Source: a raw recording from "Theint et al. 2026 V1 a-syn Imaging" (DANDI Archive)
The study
The authors inject primary visual cortex (V1) of Thy1-jRGECO1a mice with alpha-synuclein pre-formed fibrils, which seed aggregates like those of Lewy body dementias, or with a control solution, and image the awake mice through a cranial window over the following months, at rest and during visual stimulation.

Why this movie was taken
It samples spontaneous activity 2 months after injection, with the mouse head-fixed before a black screen and no visual stimulus. The file does not say which injection this mouse received. Two-photon imaging of upper-layer V1; jRGECO1a brightens in neurons and their processes when they fire and does not report aggregates. Left: fluorescence, fixed contrast. Right: same field, dF/F above each pixel's 30th percentile in this clip, black 0% to white +69%, smoothed, dim pixels damped; faint flickering grain is photon noise. The clip is a 59.6 s excerpt (600 of 3000 raw frames at 10 Hz), four averaged per frame, 0.4 s apart, so faster events blur. Pixels 1.1 µm, each panel about 410 µm wide. Frames were rigidly aligned; motion in depth remains and bleaching is uncorrected. The view may be rotated or mirrored.

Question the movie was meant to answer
Without visual stimulation, which cells or processes in this field change brightness, when, how often, and do any change together?

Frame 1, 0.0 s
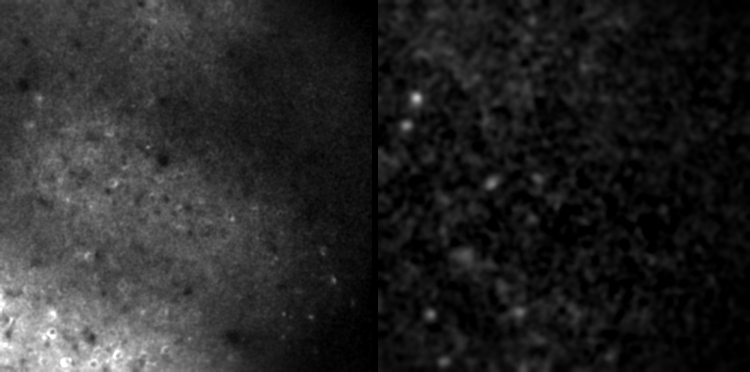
These are upper-layer neurons of primary visual cortex in an awake mouse, with Thy1-driven jRGECO1a in a subset, mostly excitatory cells in lines of this type. Spiking opens voltage-gated calcium channels, and calcium binding brightens the sensor. The signal rises quickly and outlasts the spikes by a few tenths of a second, so each transient is a delayed, smoothed report of firing. Several cell bodies appear as rings because the sensor carries a nuclear export signal (PMC6181368). The haze between them is probably neuropil, the mesh of dendrites and axons, while the round dark gaps are likely unlabelled cells or vessels in cross-section. One side is dim, perhaps from overlying vessels or uneven expression, so silence there is weak evidence.

With no visual stimulus, firing must come from recurrent cortical input, thalamus and arousal or movement signals. The experiment asks whether seeded alpha-synuclein alters such activity, but one clip from a mouse of unknown treatment cannot answer that.

At the start, activity is sparse: two neighbouring soma-sized spots stand clearly above their own baselines, with weaker ones in the middle and near the densely labelled corner. The neuropil is mildly raised at most. Whether the bright pair is starting to fire or decaying from earlier spikes cannot yet be told.

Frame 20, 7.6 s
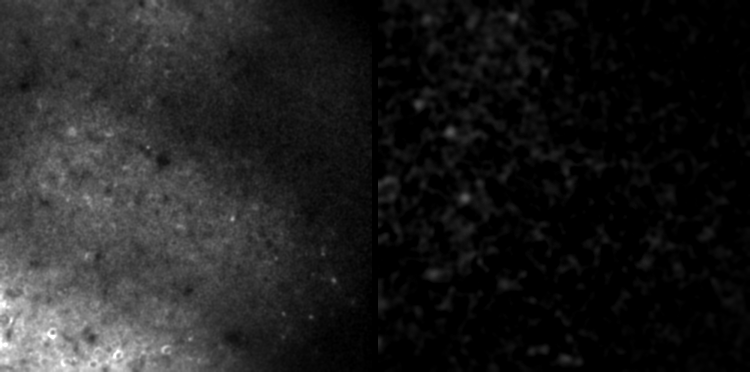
V1 neuropil pulses repeatedly here, while individual neurons fire on their own schedule. The bright pair at the start was at or past its peak: one cell is lost by 0.4 s and the other is near baseline by 1.2 s. Such rapid loss fits a burst that stopped, since somatic signals in Thy1-jRGECO1a mice halve in about 0.11 to 0.18 s (PMC6181368).

Broad rises peak at 2.0, 3.2, 5.6 and 7.2 s, with low points at 1.2, 3.6 and 6.4 s. At 2.0 s almost the whole field, dim side included, gains roughly 10% for one frame. Constant small spots near the dim side do not follow it, which argues against a change in illumination; shared synaptic input is more likely, perhaps tied to arousal or movement.

At 3.2 s a straight process about 60 µm long brightens in mid-field, probably a dendrite, and a spot at its end stays bright at 3.6 s. The strongest transient is a single soma at 4.4 s, when neuropil is low. A mid-field soma active from 0 to 0.8 s fires again at 5.2 to 5.6 s, and a different cell near the edge lights up at 6.4 s as neuropil falls.

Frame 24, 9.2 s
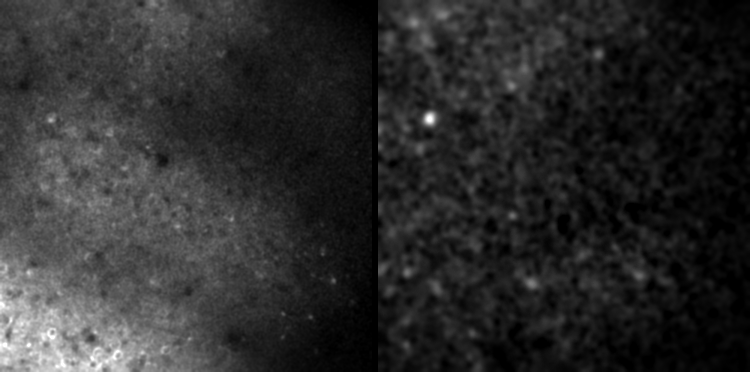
A small cluster of neighbouring neurons fires in close succession, each for well under a second. One cell brightens faintly at 8.0 s, peaks at 8.4 s and has faded by 9.2 s. A cell about 30 µm away is weak at 8.4 s and clearer at 8.8 s as the first declines. Two more nearby somata are raised at 8.8 s: one is gone by 9.2 s, while the other, already faint at 8.4 s, becomes the brightest in the field. These opposite changes in close neighbours argue against motion in depth and fit separate brief spike bursts. Shared local excitation could link them, but one staggered sequence cannot show that one cell drives the next.

The neuropil also begins to lift, clearest from 8.8 to 9.2 s, in another broad rise about 2 s after the one at 7.2 s. Here the first strong cell peaks before that rise is clear, so it need not be following it. The rises so far are spaced from about 1 to 2.4 s apart, too unevenly to call a rhythm.

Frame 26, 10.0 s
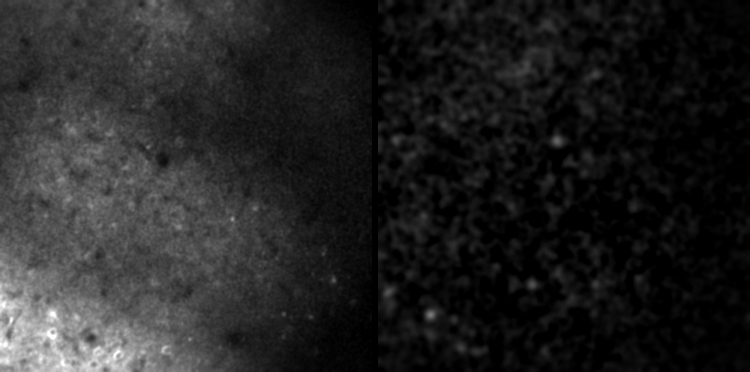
The broad lift in neuropil input is ending, while sparse firing moves to other neurons. The diffuse signal, high at 9.2 s, is lower at 9.6 s and lower again by 10.0 s, so this rise was brief, like those before it. The brightest cell of the cluster dims by 9.6 s and is gone by 10.0 s, which fits calcium clearance and sensor unbinding after a burst that was not sustained.

As the neuropil falls, one soma in the densely labelled corner brightens at 9.6 s and fades by 10.0 s, when a different cell roughly 50 µm away and another near the middle of the field appear. A third, at the field's edge, is raised in both frames. As at 6.4 s, these individual cells fire off the shared signal, so they probably follow their own local inputs. Another soma stays weakly raised throughout, suggesting longer or repeated firing.

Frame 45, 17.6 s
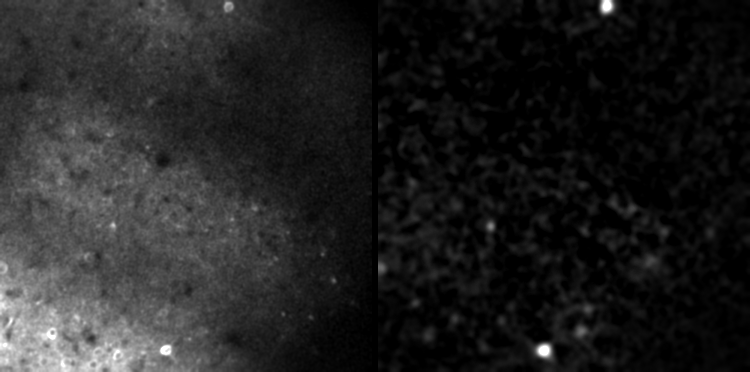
Two neurons almost 400 µm apart, at opposite edges of the field, fire strongly together at 11.2 s and again at 17.6 s. Both are the brightest cells at those moments, with labelled somata near one of them steady, which argues for real calcium entry rather than motion in depth. The pairing is loose: the cell at the far edge is already raised at 10.8 s, outlasts its partner at 11.6 s, and is weakly raised at 13.6 and 15.2 s, when its partner is not.

Neither joint event falls on a neuropil peak. Broad rises come at 12.0 and 14.4 s, each followed within 0.8 s by a steep fall, and the diffuse signal is lowest at 16.8 s before lifting at 17.2 s. A shared cortical or arousal-related input could still recruit both cells, but two coincidences are weak evidence.

Other cells follow their own timing: a small mid-field spot, soma or process, is raised at 11.2, 13.6, 15.2 and 17.6 s, through quiet and raised neuropil alike, probably by repeated brief bursts. The corner cell seen at 10.0 s is active again at 15.2 s.

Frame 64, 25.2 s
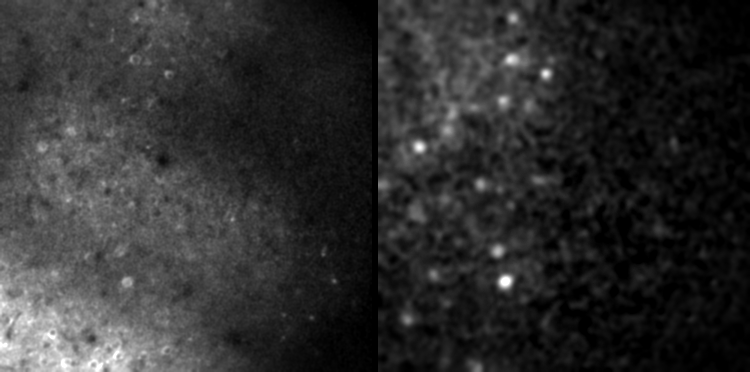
V1 moves from near silence into the strongest group activation so far, centred on one side of the field. Neuropil was widespread at 18.8 s, after the distant pair had faded, then almost absent from 20.0 to 20.4 s, the deepest trough yet. It rebounds in a single-frame broad rise at 20.8 s. One neuron fires from 21.6 s and is by far the brightest at 22.0 s while neuropil is low, and a weak broad rise from 22.8 s subsides by 24.0 s.

The group event starts at 24.8 s on one side only. By 25.2 s about ten somata are bright with the neuropil around them, which is up about 20% near one corner away from the densely labelled one and only about 5% on the far side. Several stand out as newly visible rings while constant bright spots elsewhere hold steady, which favours calcium entry over motion in depth.

Synchronous input from local recurrent circuits or an arousal-related pathway probably recruited this group. The distant pair does not join, weakening the idea that both simply follow a shared signal. The cell that fired at 22.0 and 24.0 s takes part, so it did not wait for the group.

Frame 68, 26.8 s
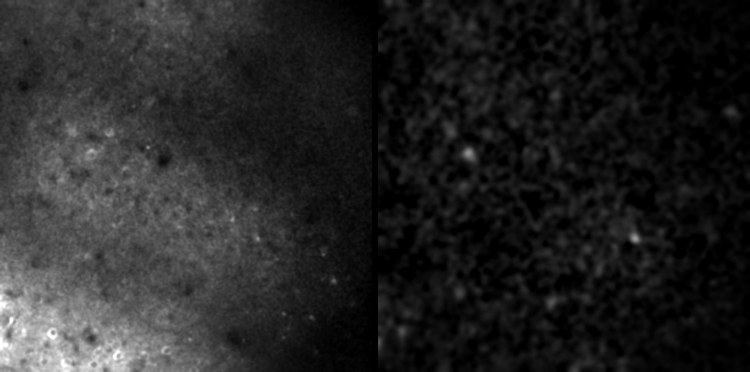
The one-sided group activation dissolves within about 1.5 s, and the cells drop out at different times rather than all at once. Neuropil falls stepwise and is low again by 26.8 s, so the shared drive has probably ended and calcium is being cleared. The brightest participant and its close neighbour hold through 25.6 s but are gone by 26.0 s, while two others fade gradually until 26.4 s, perhaps because they fired longer. Loss within 0.4 s is what jRGECO1a allows in these mice (half-decay about 0.11 to 0.18 s, PMC6181368), so the pair simply stopped spiking together.

Other neurons fire as the group fades. A cell near the field's edge is weak at 25.6 s and the brightest by 26.0 s, when a small mid-field spot also appears briefly. Another spot, about 80 µm further toward the dim side, is raised at 26.4 and 26.8 s, and a soma within the former active region, faint at 26.4 s, brightens by 26.8 s. These late starts suggest local inputs outlasting the shared one, but do not show activity spreading from cell to cell.

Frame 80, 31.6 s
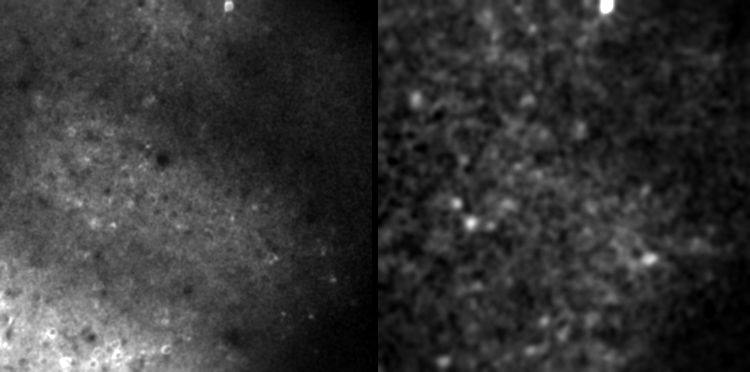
V1 neuropil sinks to a deep trough here, then ends in the largest broad rise so far. From 26.8 to 28.4 s only scattered cells fire, with a modest diffuse lift at 28.0 s, and the diffuse signal nearly vanishes at 30.0 s. Two mid-field spots stay raised through this trough, from 29.2 to 30.8 s, so their spiking does not need a strong shared input. A soma nearer the bottom edge is bright at 29.2 s, absent at 30.0 s and back at 30.8 s with several others, fitting two separate bursts.

At 31.2 s, before the broad rise, the far-edge cell begins to brighten while its distant partner of 11.2 and 17.6 s fires, a third coincidence. By 31.6 s neuropil rises by about 15%, more toward the dim side, different somata light up, and the edge cell is very bright. A movement or arousal signal could drive this. The fine pattern of labelling in mid-field starts to change in the same frame, so a small shift in depth may add to the diffuse rise. The edge cell's earlier start and its previous bursts favour real firing.

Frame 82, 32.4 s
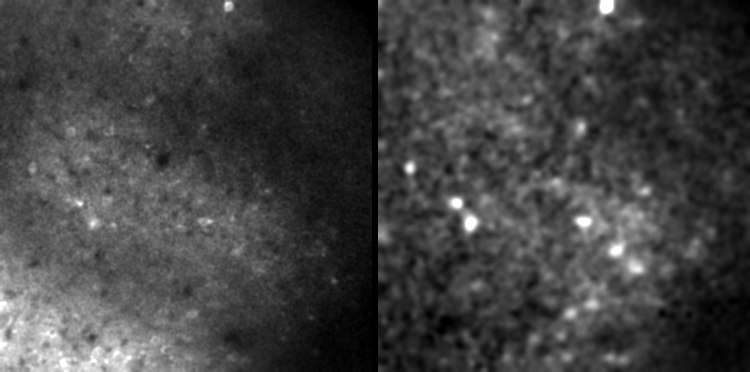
Two neighbouring neurons, about 30 µm apart, strengthen together from 31.6 to 32.0 s and hold to 32.4 s, probably through continued spiking that adds calcium as fast as it is cleared. They already brighten by 32.0 s, while the corner rings hold steady and neuropil dips slightly, so this early rise is hard to explain by focus. A soma on the other side of mid-field fades over the same 0.4 s, as after a brief burst.

At 32.4 s neuropil lifts again, to about 25% above its usual level, and three somata light up in a loose row near that fading cell, with another soma far across the field. Shared excitatory or arousal input could recruit them, but the corner rings blur, losing about a fifth of their contrast, and small spots near the dim side weaken in this frame, so the plane has probably shifted and some of these cells may have moved into focus. The edge cell stays bright through this apparent shift, which supports sustained firing.

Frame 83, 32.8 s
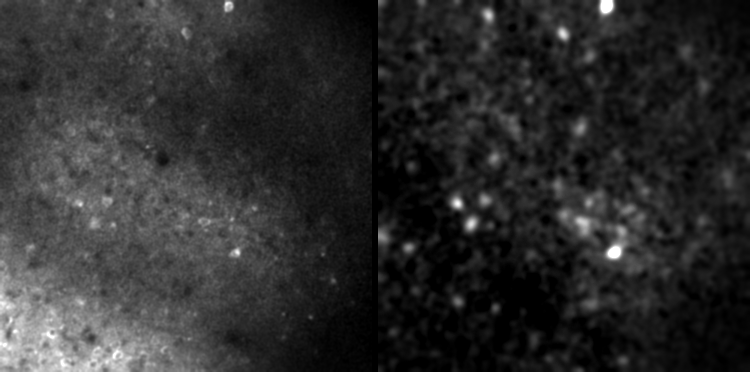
The broad neuropil signal collapses within 0.4 s, probably by both falling input and the tissue settling back in depth. The speed alone would not require movement, since jRGECO1a signals in these mice can halve in under 0.2 s (PMC6181368). But the corner rings sharpen and the small spots near the dim side return, while the far soma that lit up at 32.4 s disappears along with some faint rings. That soma may therefore only have passed through focus.

The neighbouring pair stays raised but dimmer across both apparent planes, which fits real firing now subsiding. A third soma about 30 µm away is newly raised. The row splits: its middle cell becomes the strongest, one end cell dims into a diffuse patch and the other is nearly gone. The middle cell may still be spiking, though refocusing could add to its rise, as it could for two somata that stand out more clearly on the edge cell's side of the field. That edge cell stays bright, again favouring sustained firing.

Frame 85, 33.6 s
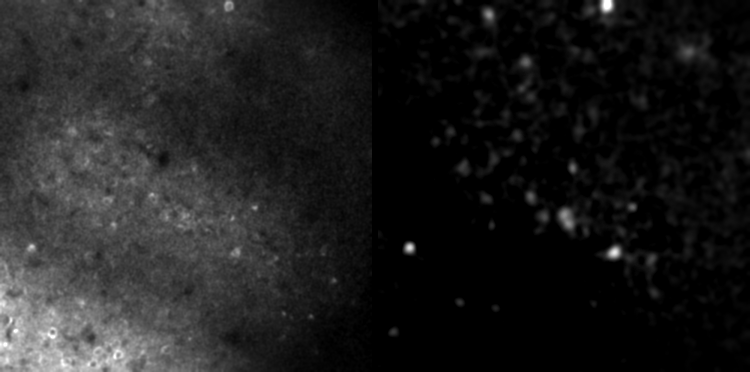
The surge of shared activity is ending: neuropil falls stepwise through 33.2 s and is almost absent by 33.6 s, as expected when common input stops and calcium is cleared. The neighbouring pair dims by 33.2 s and is gone by 33.6 s, and its third neighbour fades to a trace, so this small group winds down together. The strong cell in the row holds to 33.2 s before dimming, consistent with spiking that stopped later. A soma on the edge cell's side peaks at 33.2 s, as neuropil falls, and has halved by 33.6 s, a burst off the shared signal.

Between the pair and the densely labelled corner, a soma weak at 32.8 and 33.2 s becomes bright by 33.6 s as neuropil collapses, probably a separate burst. Focus remains an alternative: the corner rings change again and the haze there dims disproportionately, so tissue has probably not settled in depth. An elongated mid-field patch that shifts shape could likewise be different processes entering the plane. The edge cell stays bright throughout, supporting prolonged or repeated firing.

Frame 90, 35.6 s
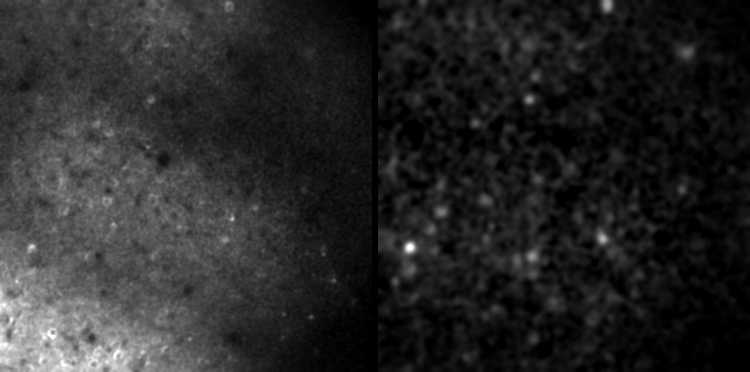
V1 drops from the fading surge into near silence, then neuropil input returns across most of the field. From 34.4 to 34.8 s almost no cell or process rises above its baseline, so common excitatory drive has probably paused. The mid-field patch dims by 34.0 s and is a trace by 34.4 s. However, small constant spots and the corner rings are still altered over the same step, so a shift in depth may deepen this trough.

The soma between the former pair and the densely labelled corner fades to a trace at 34.4 s, recovers weakly, and is the field's brightest by 35.6 s. This fits two bursts about 2 s apart. The edge cell dims sharply from 34.0 s but never vanishes, and by 35.6 s it is clearly bright again, so its firing weakens and resumes.

The broad rise comes mainly within 0.4 s, at 35.6 s, with several somata. Corner rings look steady from 35.2 s, favouring real synaptic activity, perhaps arousal-related, over motion. The brightest soma was already rising before it.

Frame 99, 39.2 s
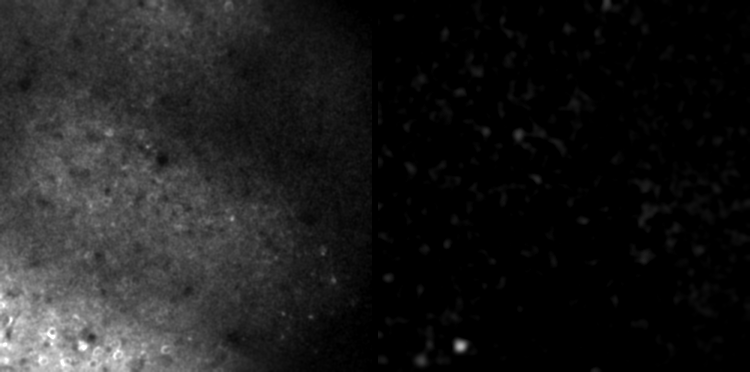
Shared input to V1 comes in brief pulses here and then stops, while one neuron in the densely labelled corner keeps firing. Neuropil falls by 36.0 s, rises again to a peak at 36.8 s, most strongly away from the dim side, along with several somata, fades by 37.6 s, and lifts a third time at 38.4 s. By 39.2 s it is nearly absent. The corner rings keep their contrast through this trough, so it probably reflects a real pause in input.

Two corner cells about 45 µm apart differ in timing. One is bright at 36.8 s and gone by 37.6 s, returning more weakly at 38.8 s. The other is faint at 38.0 s, bright from 38.4 to 38.8 s and still bright at 39.2 s. Persisting through the trough, the second probably follows local drive or continued spiking.

Two adjacent spots near the dim side brighten at 38.0 to 38.4 s, but a dark patch appears beside them, so local tissue movement may contribute. The edge cell, bright at 35.6 and 36.0 s, fires again at 38.8 s, when its distant partner is also weakly raised.

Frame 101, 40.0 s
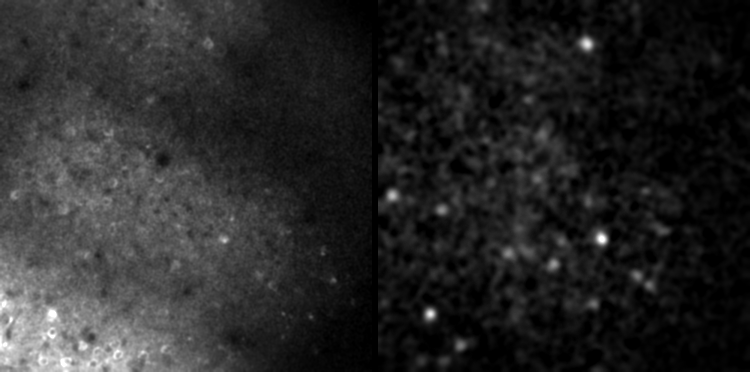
V1 leaves the trough as broad excitatory input returns, but the first strong firing is in the densely labelled corner. At 39.6 s the persistent corner cell brightens further, suggesting another burst, while a neighbour about 50 µm away and a cell at the field's edge light up with only a weak neuropil rise. By 40.0 s the persistent cell has dimmed and the edge cell is gone, but the neighbour stays bright, so they are not locked together.

Neuropil then rises widely away from the dim side and more somata join. One mid-field soma, faint at 39.6 s, becomes the brightest. It had already fired at 35.6, 37.2 and 38.4 s, so this is a repeatedly active cell rather than one newly brought into view. Another soma more than 200 µm away appears abruptly. Shared recurrent or arousal-related input could recruit them. The corner rings and the dark vessel-like gaps stay as they were, so the new rings in mid-field are most simply cells that have begun to fire.

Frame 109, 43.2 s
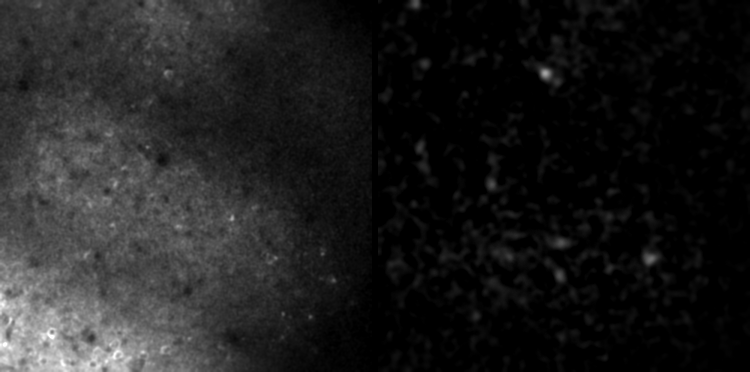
V1 neuropil stays broadly raised from 40.0 to 42.0 s, suggesting that shared excitatory input is sustained here rather than a brief pulse, while different neurons fire within it. The mid-field soma has dimmed by 40.4 s and the far one is gone, a loss that fits bursts ending and the fast decay of jRGECO1a.

Three corner somata are bright at 40.4 s, one of them the persistent cell firing again. Two have faded by 41.2 s, but one stays raised until 41.6 s, probably through repeated or longer firing. Near the field's edge, one of the pair that was bright at the start is raised from 40.8 s, peaks at 41.6 s and dims by 42.0 s, when a strong transient appears near the dim side, with two mid-field cells. That cell near the dim side is still bright at 42.4 s, weak at 42.8 s and slightly clearer at 43.2 s, perhaps a second burst.

Neuropil drops by 42.4 s, first and furthest on the side away from the labelled corner, with scattered mid-field somata still raised, and is low everywhere by 43.2 s. A distant soma then stands out as the brightest, fitting local drive.

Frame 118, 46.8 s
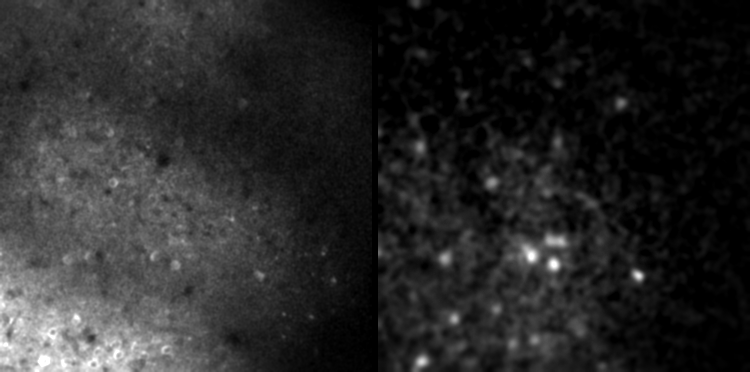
V1 moves from scattered firing under modest neuropil input into an abrupt group activation in the lower mid-field. The distant soma is gone by 44.0 s. At 44.4 s three neighbours near the dim side rise together, then separate: one is the brightest of them at 45.6 s, while another is raised at 46.4 s and stronger at 46.8 s. Sharing input once therefore does not lock their spiking. In the densely labelled corner, one soma flares at 44.8 s and has faded by 45.6 s with nearby rings largely steady, fitting a brief strong burst. A mid-field soma raised at 45.6 s peaks at 46.0 s as the brightest in the field and persists as neuropil falls at 46.4 s, probably through continued local drive.

By 46.8 s neuropil lifts by about 10% on one side while the opposite side stays low, with two very bright close somata, an adjacent patch and several others. Shared local or recurrent input probably recruited them. Some corner cells fire in the same frame, but steady corner rings and small spots keep their contrast, so a depth shift is unlikely to be the main cause. The cell near the dim side was already active, making its firing more secure.

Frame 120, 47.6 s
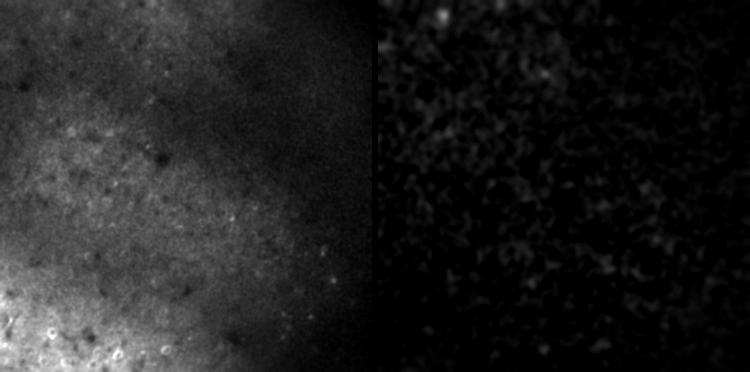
The lower mid-field group activation lasts less than a second, and V1 falls back toward silence. At 47.2 s the two bright neighbours are much dimmer, the adjacent patch is faint and several other somata have gone, while the cell near the dim side stays bright. This staggered loss fits shared drive ending while that cell, active earlier, spikes a little longer.

By 47.6 s all of them are at or near baseline and the lower neuropil is almost dark. jRGECO1a can lose this much signal in 0.4 s once spiking stops (half-decay about 0.11 to 0.18 s in these mice, PMC6181368). The corner rings and dark gaps look the same before and after, so the mid-field rings probably vanish because those cells have fallen silent.

On the opposite side, neuropil that was quiet at 46.8 s is weakly raised from 47.2 s, and one soma near the edge, faint then, becomes the field's brightest by 47.6 s. It probably fires on separate local input.

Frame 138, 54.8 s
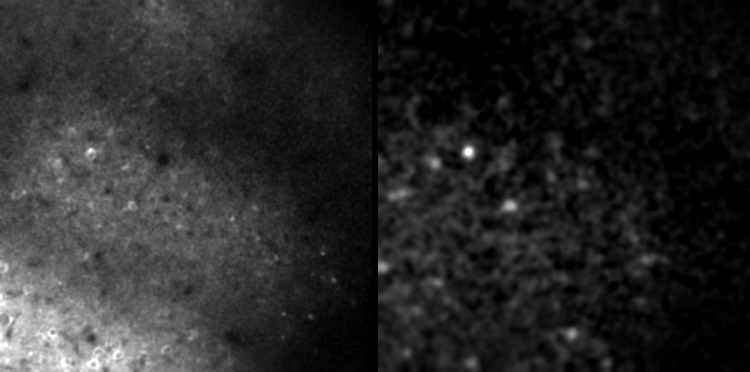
V1 runs through two broad rises in excitatory input, near 50.4 to 51.2 s and at 54.8 s, with individual neurons firing between them. Neuropil is almost silent from 48.0 to 48.8 s. At 50.4 s it rises first on the side opposite the densely labelled corner and by 51.2 s remains only on the labelled side. It then returns weakly to the opposite side at 52.0 to 52.4 s, and nearly vanishes at 53.2 s before the second, wider rise. This shift could be successive local inputs or a travelling one. One mid-field soma brightens at 51.2 and 54.8 s and not between, suggesting it shares this input, though two coincidences are few.

Other cells fire apart from the rises: one near the left-out edge is the brightest at 50.0 s, another at 52.4 s. The brightest soma at 54.8 s was already active at 53.6 s, when neuropil was low, so its firing began before the second rise. A corner soma flares at 53.6 s and fades by 54.8 s while its ring stays visible, strong evidence for a brief burst. An edge cell above that corner fires strongly at 49.2 s, stays raised to 51.2 s, is absent at 52.4 s and peaks again at 54.0 s, as in repeated firing.

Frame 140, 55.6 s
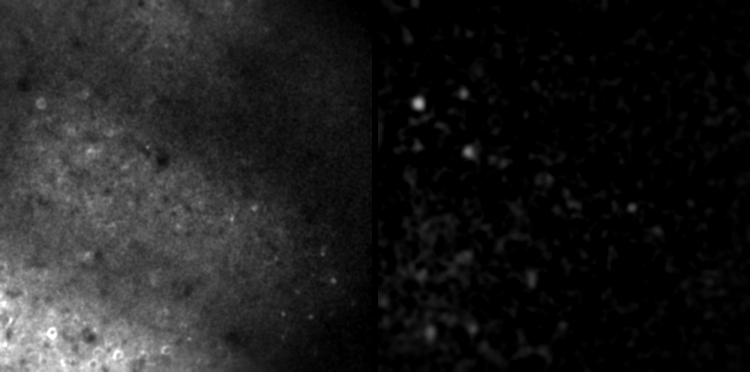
The second broad rise in excitatory input ends quickly: neuropil is well down by 55.2 s and by 55.6 s almost absent, except for a weak residue toward the densely labelled corner. The mid-field soma that brightened in both rises dims with it and is gone by 55.6 s, modestly supporting a shared input. The brightest soma falls to about a third of its peak within 0.4 s, which fits jRGECO1a after a burst that stopped. Corner rings and constant small spots near the dim side are unchanged, so the rings that fade here are most simply cells falling silent. That soma's partial recovery at 55.6 s is probably another burst.

As the shared signal falls, a soma about 80 µm away appears at 55.2 s and becomes the field's brightest by 55.6 s, joined by a fainter one roughly 50 µm from it. Both were active earlier in the clip, the first most recently at 51.2 s, so local drive is more likely than a new plane. A corner soma whose ring stays in view also rises weakly at 55.6 s, again suggesting firing outside the broad rise.

